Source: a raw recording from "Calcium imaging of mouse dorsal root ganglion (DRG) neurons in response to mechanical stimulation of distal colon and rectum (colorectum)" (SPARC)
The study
The authors remove mouse colorectum with its spinal nerves and DRGs still attached, stimulate the colorectum mechanically (distension, mucosal shear) and chemically, and image whole ganglia to find which neurons respond and at which spinal levels.

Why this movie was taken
One of many routine recordings, not chosen for what it shows. Live ex vivo L1 DRG, female mouse, 19.7 weeks, zymosan group; VGLUT2 sensory neurons express GCaMP6f (brighter when calcium rises). Widefield. The stimulus, read from the file name, is fluid flow along the colorectal lining; onset times are not recorded. Only a small share of neurons serve the colon. Top panel: fluorescence, reduced in size. Bottom: same field, aligned, each spot's rise over its baseline relative to its surroundings (black none, white 4%), lightly smoothed in space and time. It hides field-wide changes; focus shifts, movement or debris can light it up, and rings or crescents during shifts are probably dust. 175 frames, 0 to 34.8 s, one kept in 12, so brief events can be missed. Scale not recorded; the record's frame rate does not fit this file.

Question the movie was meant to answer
Do any neurons in this ganglion change calcium during mucosal shear, and if so which, when and for how long?

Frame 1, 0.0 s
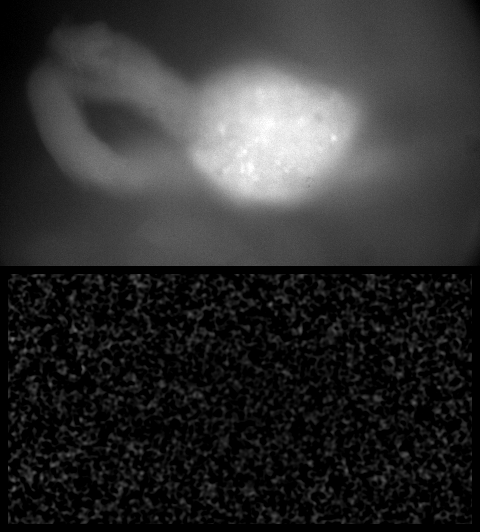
This L1 dorsal root ganglion houses the cell bodies of sensory neurons, each sending one axon branch to the periphery and another into the spinal cord. The fibre bundles leaving the ganglion, two of them joined in a loop, are probably spinal nerve and root, though the frame does not show which is which. They glow far less than the ganglion, where GCaMP6f-filled VGLUT2 somata are packed together.

In colorectal afferents, flow over the mucosa can deform the endings and open mechanically gated channels. If the depolarisation triggers spikes, these travel to the ganglion and can invade the soma, where voltage-gated channels admit calcium and GCaMP6f brightens. From other work, such signals rise within a fraction of a second and decay over about a second or longer. L1 reaches the colon mainly through the lumbar splanchnic pathway and also serves other tissues, so few responders are expected; zymosan treatment, used to sensitise colonic afferents, might add some.

For now no neuron stands out as active. The change map carries only fine speckle, as strong outside the ganglion as within it, which is noise. The few bright somata probably hold more indicator, have higher resting calcium or lie nearer focus; brightness alone does not mean firing.

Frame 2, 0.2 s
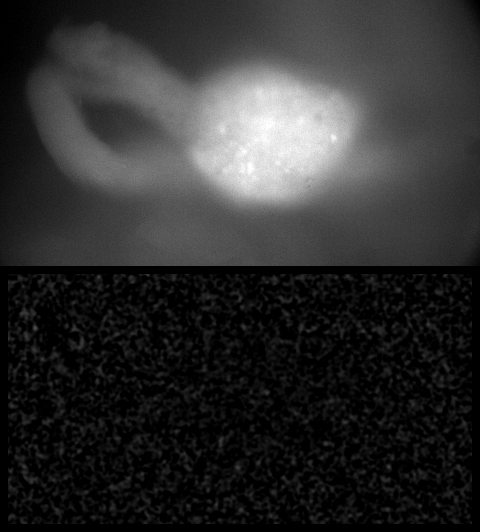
The ganglion's neurons stay at rest: over these 0.2 s no soma shows a calcium rise that stands out from the noise, and the same few bright cell bodies hold their places and relative brightness. Their glow therefore still reads as resting GCaMP6f signal rather than firing. The change map is fainter everywhere, including over the fibre bundles and the empty surroundings, so this is less noise in the measurement, not neurons quietening together.

The silence says little about the afferents' sensitivity yet. Flow over the mucosa may not have begun, or it may be driving only endings whose somata sit in other ganglia or too deep here to resolve. One or two spikes might also admit too little calcium to show above the out-of-focus glow of the packed neighbours. What this interval does provide is a quiet reference against which a later, soma-sized rise lasting several frames can be judged.

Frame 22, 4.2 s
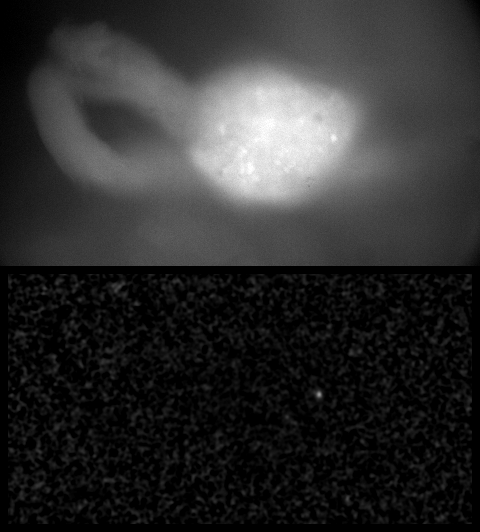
One neuron now appears to be taking up calcium, the first candidate responder in this ganglion. The cell lies in the half away from the looped bundles, near the brightest soma there but distinct from it. Its GCaMP6f rise is absent at 2.2 s, faint at 2.8 s, clear by 3.6 s and still present at 4.2 s, at roughly 2–3% above its surroundings. That persistence in one compact, soma-sized place separates it from the speckle. Movement is an unlikely cause, because the bright somata nearby show no matching change.

The build-up over a second or so, although lengthened somewhat by smoothing, suggests calcium entering with successive spikes faster than pumps clear it, rather than a single spike. The cell was not conspicuous at rest, which supports not equating brightness with firing. Shear-evoked input from the colon could drive it, but with the onset unknown, spontaneous firing is equally possible. No other neuron clearly joins it.

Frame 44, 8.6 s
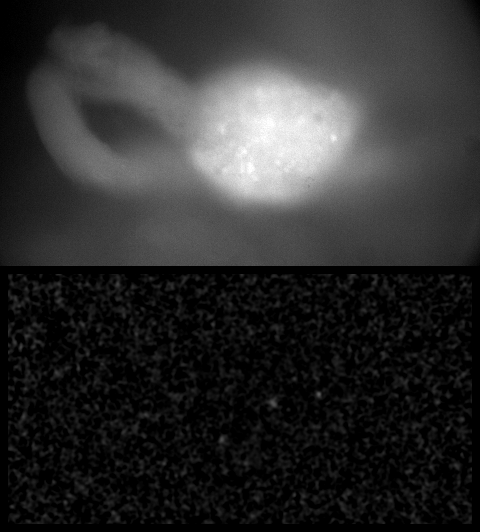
The first neuron keeps its calcium raised throughout this interval, now about 6 s after its rise began, although the GCaMP6f signal is weaker at 8.6 s than at 4.2 s. In DRG somata of a similar colorectal preparation GCaMP6f returns to baseline within 1–2 s (PMC6513768), so one early burst would probably have faded by now. Continued spiking at a falling rate fits better, perhaps as an ending adapts to steady flow, though slow calcium clearance in the soma could also prolong it.

A second neuron, closer to the ganglion's margin in the same half, starts to take up calcium at about 6.4 s and peaks at 7.2 s at about 1.6%. It flickers once more at 8.0 s and has nearly cleared by 8.6 s, so it probably fired a short group of bursts. At 8.6 s a fainter, rounded rise of about 1% near the centre may be a third cell, still provisional. A flicker toward the looped bundles is less credible. It lies on a sharp brightness edge beside the bright cluster and tends to pulse with small sideways movements of the tissue, so it is probably not calcium. The first and second neurons follow different time courses, which argues against a shared movement artefact but does not establish that shear drives them.

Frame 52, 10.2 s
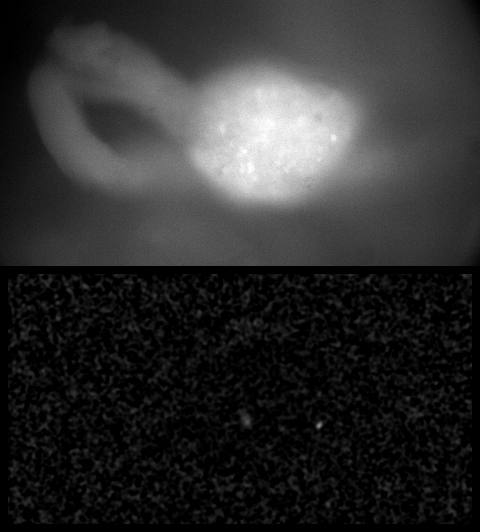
The second neuron fires again and a new neuron joins it, while the first neuron's calcium subsides. The second neuron, whose soma had nearly cleared at 8.6 s, shows a small rise at 9.0 s, dips at 9.4 s and climbs to about 2% by 10.2 s. Its calcium therefore comes in repeated pulses, as expected from recurring short bursts rather than one response. The new rise is broader and somewhat elongated, within the cluster of bright somata toward the looped bundles. It is absent at 9.6 s, faint at 10.0 s and about 1% at 10.2 s, so it may be one blurred cell or two adjoining ones. A rise within about half a second fits new spiking. A weak patch also appears at the ganglion's edge, but overall sharpness does not change, so refocusing is an unlikely cause.

The first neuron falls to under 1% by 10.2 s, about 8 s after its rise began, probably because its firing slowed or stopped and calcium was cleared. The provisional central rise persists to 9.0 s and then fades toward noise, which fits brief firing. Responses so far are staggered, with no common onset that would identify shear as the trigger.

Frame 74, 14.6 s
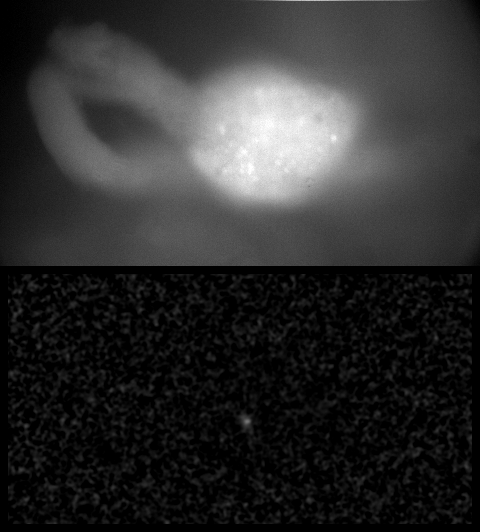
The neuron in the bright cluster toward the looped bundles holds its calcium up through this interval. Its GCaMP6f signal reaches about 2.3% by 11.6 s, stays near 2% to 13.8 s and is weaker but present at 14.6 s, over 4 s after it appeared. As with the first responder, this suggests repeated spiking that renews calcium entry, though slow clearance could contribute. The elongated patch has become one compact core with a halo, so a single soma, its light scattered by tissue, now seems likelier than two cells. Neighbouring somata show no matching rise and the ganglion's sharpness stays constant, so movement or refocusing is an unlikely cause.

The second neuron keeps bursting, with diminishing strength. Its calcium peaks at 10.4 and 11.6 s at about 2%, then only at about 1% at 13.2 s and 0.5% at 14.4 s, and almost clears between peaks. Intervals of 1.2–1.6 s suggest irregular bursts that each load the soma before pumps empty it. The first neuron reaches baseline by about 11.4 s. The three cells' different time courses argue against a shared artefact, but could reflect different afferent types or unrelated spontaneous firing. A brief spot at the fibre loop near 10.8 s lies on the loop's inner edge, outside the ganglion, and probably reflects slight sideways movement rather than axonal calcium.

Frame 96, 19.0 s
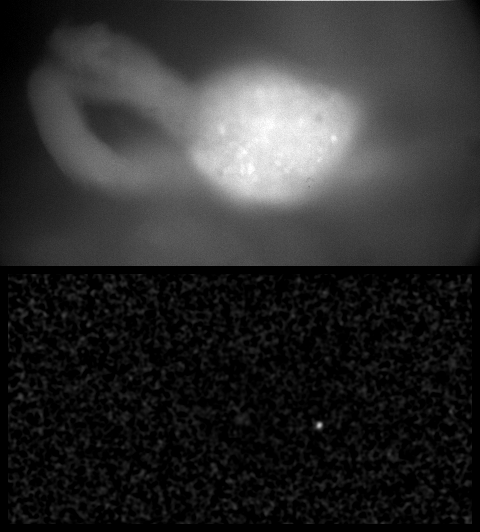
The second neuron, until now active only in short bursts, moves into a strong, sustained calcium rise while the cluster neuron fades. After a last small burst at 15.4 s its soma is almost clear at 15.8 s. Its GCaMP6f signal then climbs to nearly 2% by 16.8 s, holds there, and reaches about 3% at 18.6–18.8 s. A plateau that steps up after 2 s suggests spiking frequent enough that calcium enters before the previous load has been cleared, so the earlier separate pulses now merge. The signal occupies the same compact site as the earlier bursts, and the soma becomes visible in the fluorescence by 19.0 s. The brightest soma nearby shows no matching change and the ganglion's sharpness does not alter, so a real calcium rise is the best reading.

The cluster neuron dips at 15.4 s, recovers at 16.0 s, then fades to about 0.5% by 19.0 s, about 9 s after it appeared, probably as renewed firing gave way to clearance. Its halo beside this sharper soma suggests a cell away from the focal plane. A faint, broad patch in the upper ganglion peaks near 18.2 s at about 0.6% and is weaker by 19.0 s, so it remains provisional. Neither change identifies shear onset.

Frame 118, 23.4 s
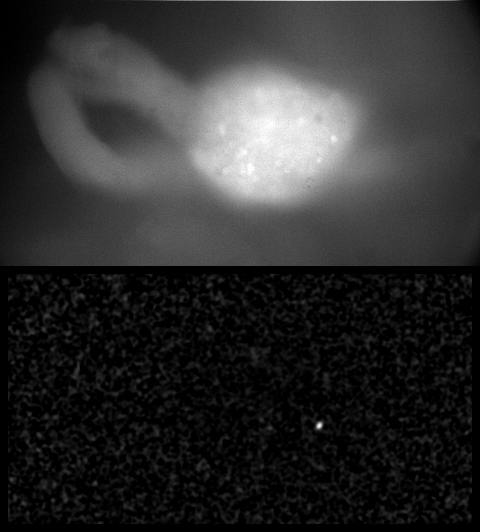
The second neuron keeps reloading with calcium and is now the dominant responder. Its GCaMP6f signal stays near 2–2.6% to 20.6 s, falls by about half by 21.2–21.4 s, recovers by 22.0 s and climbs to about 3.5% at 23.4 s, its strongest so far. A fall and regrowth in the same soma argues against slow clearance after one burst. Firing probably paused or slowed, then resumed, so the soma admitted calcium again before it had fully cleared. The soma also stands out in the fluorescence at 23.4 s, while the brightest soma nearby and the ganglion's sharpness stay unchanged, so refocusing is an unlikely explanation.

The cluster neuron is not quite finished. Two small rises of about 1%, at 19.6 and 20.8 s, suggest brief renewed firing before it fades to near noise by about 22 s. A fainter, compact rise begins between these two cells at about 22 s and is near 1% by 22.8–23.4 s. Its persistence suggests another neuron firing weakly or lying out of focus, though it is close enough to noise to remain provisional. A sharper spot near the bright cluster at 20.8–21.0 s, on a brightness edge, and traces along the fibre loop probably reflect slight movement. Sustained shear drive and spontaneous bursting both remain possible.

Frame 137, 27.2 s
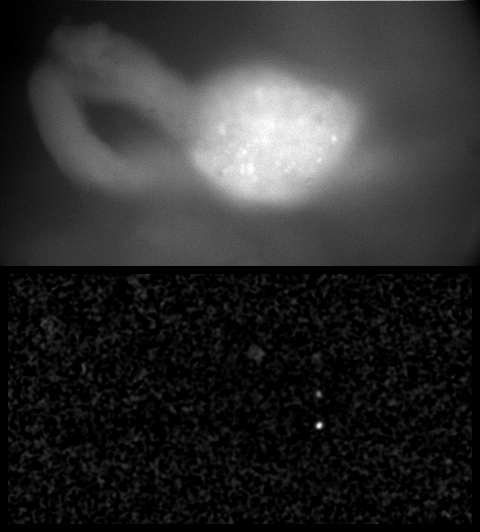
The dominant neuron goes through another cycle of partial calcium clearance and reloading. Its GCaMP6f signal is about 3.6% at 24.0 s, falls by two-thirds to 1.2% at 24.8 s, is already recovering at 25.2 s and is back near 3.6% at 27.2 s. The fall within 0.8 s shows that this soma can lower its calcium quickly, so its long activity probably reflects repeated or continued firing rather than one slow decay. The two deepest dips are about 3.4 s apart, but smaller dips come between them and the neuron's earlier bursts were 1–2 s apart, so no regular rhythm can be claimed.

The first neuron, quiet since about 11 s, becomes active again at its original site, rising from 26.4 s to nearly 2% at 27.2 s. It was silent during the dominant cell's previous peak, so the two do not simply share one artefact.

The broad patch in the upper ganglion reappears from 23.8 to about 25.4 s, reaching 1%, fades, and returns at 27.2 s. Recurrence at one place makes an out-of-focus soma more plausible. The faint cell between the dominant and cluster neurons stays near 1% to about 25.5 s and then weakens. Shear is still unproven as the trigger.

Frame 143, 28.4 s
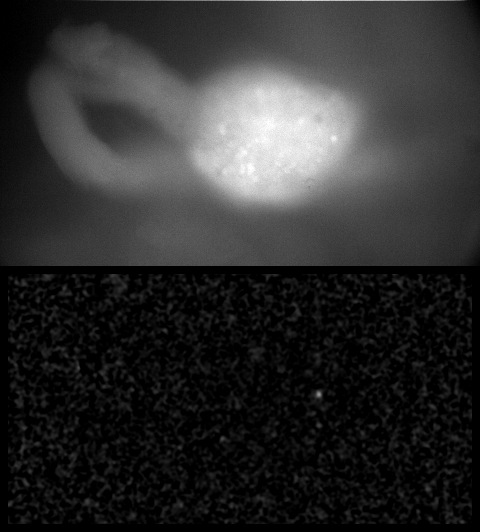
The dominant neuron clears its calcium again while the first neuron stays active. The dominant soma's GCaMP6f signal falls steadily from about 3.6% at 27.2 s to under 1% at 28.4 s, halving in roughly 0.8 s. That pace fits a burst that has ended, with pumps and buffers removing calcium: in DRG somata of a similar preparation GCaMP6f returns to baseline within 1–2 s (PMC6513768). The soma also loses prominence in the fluorescence. Several falls have now been seen, but their spacing and depth vary, so they show firing that starts and stops rather than an established rhythm.

The first neuron keeps its calcium near 2%, so it probably continues to spike. The two cells' opposite trends argue against a shared focus shift and suggest that each has its own firing pattern.

The broad upper patch fades to about 0.5%. A faint spot near the bright cluster toward the looped bundles lies on the edge that flickers with small tissue movements, so it is probably not a responding cell.

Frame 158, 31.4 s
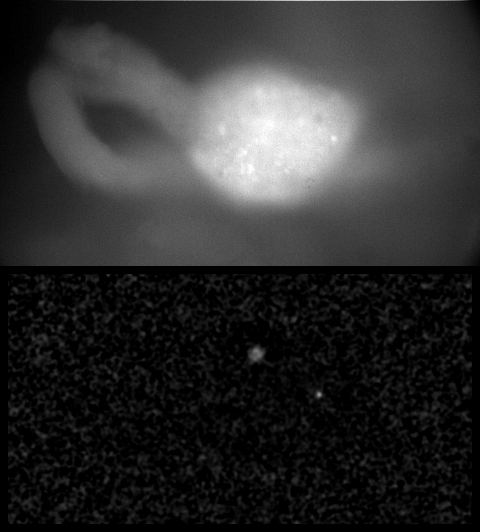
A neuron in the upper ganglion now takes up calcium strongly, at the site of the recurring broad patch. Its GCaMP6f signal is weak at 30.0 s, faint at 30.4 s, clear by 30.8 s and strongest at 31.4 s, at about 1.5–2% above its surroundings. Growth over about a second fits successive spikes adding calcium. The signal is rounded but about twice as wide as the active somata nearby. One blurred cell is the best explanation, because in another shear recording of this ganglion, made at a different focal layer, a compact and much brighter soma lights up at the same site. The ganglion's sharpness changes little here, so refocusing is unlikely to have created the rise.

The first neuron keeps its calcium near 2% throughout, now nearly 5 s after its second rise began, which suggests continued spiking. The previously dominant neuron reaches baseline by 29.0 s and makes only one small rise, under 1%, at 29.6–29.8 s, probably a brief weak burst. Its active period is therefore ending. The first neuron and the upper source started about 4 s apart, and this staggered activity still does not show that shear is the trigger.

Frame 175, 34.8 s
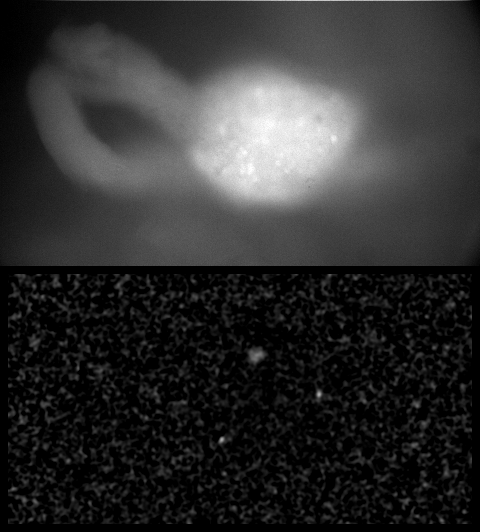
Two neurons hold their calcium up to the end of the recording. The upper-ganglion cell stays near 1.6–2%, now over 4 s after its rise, and the first neuron stays near 2% for about 8 s since it became active again. Such plateaus suggest that continued spiking balances calcium clearance, because one burst would be expected to fade within a second or two, though slow clearance could contribute. The ganglion's position and sharpness are steady here, so drift is an unlikely cause.

A compact spot near the bright cluster toward the looped bundles appears only in the last frame, where noise is higher everywhere. It lies on a brightness edge that has tended to flicker with sideways tissue movement throughout, so it should not be counted as a responding cell. The dominant neuron stays essentially silent, and its fluorescence has returned to its starting level, as expected once firing stops.

Overall, four neurons in this L1 ganglion very probably changed calcium, with activity from bursts of about a second to bouts of about 12 s, and one or two fainter cells may have done so. Their staggered starts suggest separate drives or thresholds, but without stimulus timing or a no-flow control, shear-evoked and spontaneous firing cannot be separated.

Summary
In this L1 ganglion, sensory neurons whose axons fire can be invaded by spikes. Calcium then enters the soma, GCaMP6f brightens, and the signal fades as calcium is cleared. Most of the resolvable population stayed quiet.

Four sites carried clear, sustained changes. The first neuron was active from about 2.4 to 11 s and again from 26.4 s to the end. The second, later dominant, neuron is one cell throughout: it fired separate bursts from about 6.4 to 15.4 s, then stayed active with partial dips from about 16.2 to 28.5 s, reaching about 3.6%. A neuron in the bright cluster was active from about 9.8 to 22 s, fading slowly. A broad source in the upper ganglion flickered at about 18, 25 and 27 s and held from 30.4 s. Two fainter rises, near the centre at 8.6 s and between the cluster and dominant neurons at about 22–26 s, are provisional. A spot by the bright cluster and traces at the fibre loop tended to flicker with sideways tissue movement and were probably not calcium.

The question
Partly answered. Four neurons very probably changed calcium: their changes are far larger than at most places in the ganglion, the brightest soma stayed flat and the ganglion's sharpness barely changed. Three are also supported by other recordings of this ganglion: the dominant and cluster neurons light up during a probable distension recording at the same layer, and the upper source during shear at another layer.

Whether shear drove any of them is not established, since flow onset is unknown. In mice, mucosal afferents are rare in the splanchnic supply, normally silent at rest, and answer stroking with a brief burst; afferents answering both stretch and mucosal contact are described only in the pelvic supply (PMC6288476). Long bouts in the dominant and cluster neurons, seen in both kinds of recording, therefore fit ongoing firing or broader or sensitised mechanosensitivity better than a pure mucosal response. Durations depend on the uncertain frame timing.

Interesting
1. The upper source is the best candidate for a repeatable shear response. It rises at about 30 s both here and in the other shear recording, and shows no comparable sustained rise in two distension recordings. In the other layer it is a compact, much brighter soma, so the broad signal here is most likely one out-of-focus cell rather than a coupled group. Two recordings without stimulus times are too few to be sure; repeated flow with a recorded onset would test it.

2. The dominant neuron changed from separate bursts 1–2 s apart to sustained activity, then stopped. GCaMP6f in DRG somata usually returns to baseline within 1–2 s and summates at firing above about 0.5 Hz (PMC6513768), so more frequent firing could merge the bursts. The bout overlaps a slow creep of the ganglion from about 9 to 27 s, which might reflect flow pulling on the tissue, but that is a guess. The fluctuations are convincing; a fixed rhythm is not. Full-rate imaging with single-unit recording under measured flow would test this.

3. The first neuron was active twice, with a quiet gap of about 15 s, and fell silent while the dominant neuron was most active. It could be following changes in flow or gut movement, or firing spontaneously in bouts. In inflamed mouse paws, lidocaine on the nerve silenced spontaneous DRG activity (PMC11017743), so nerve block between colon and ganglion, with no-flow periods and saline controls, would show where this firing begins.

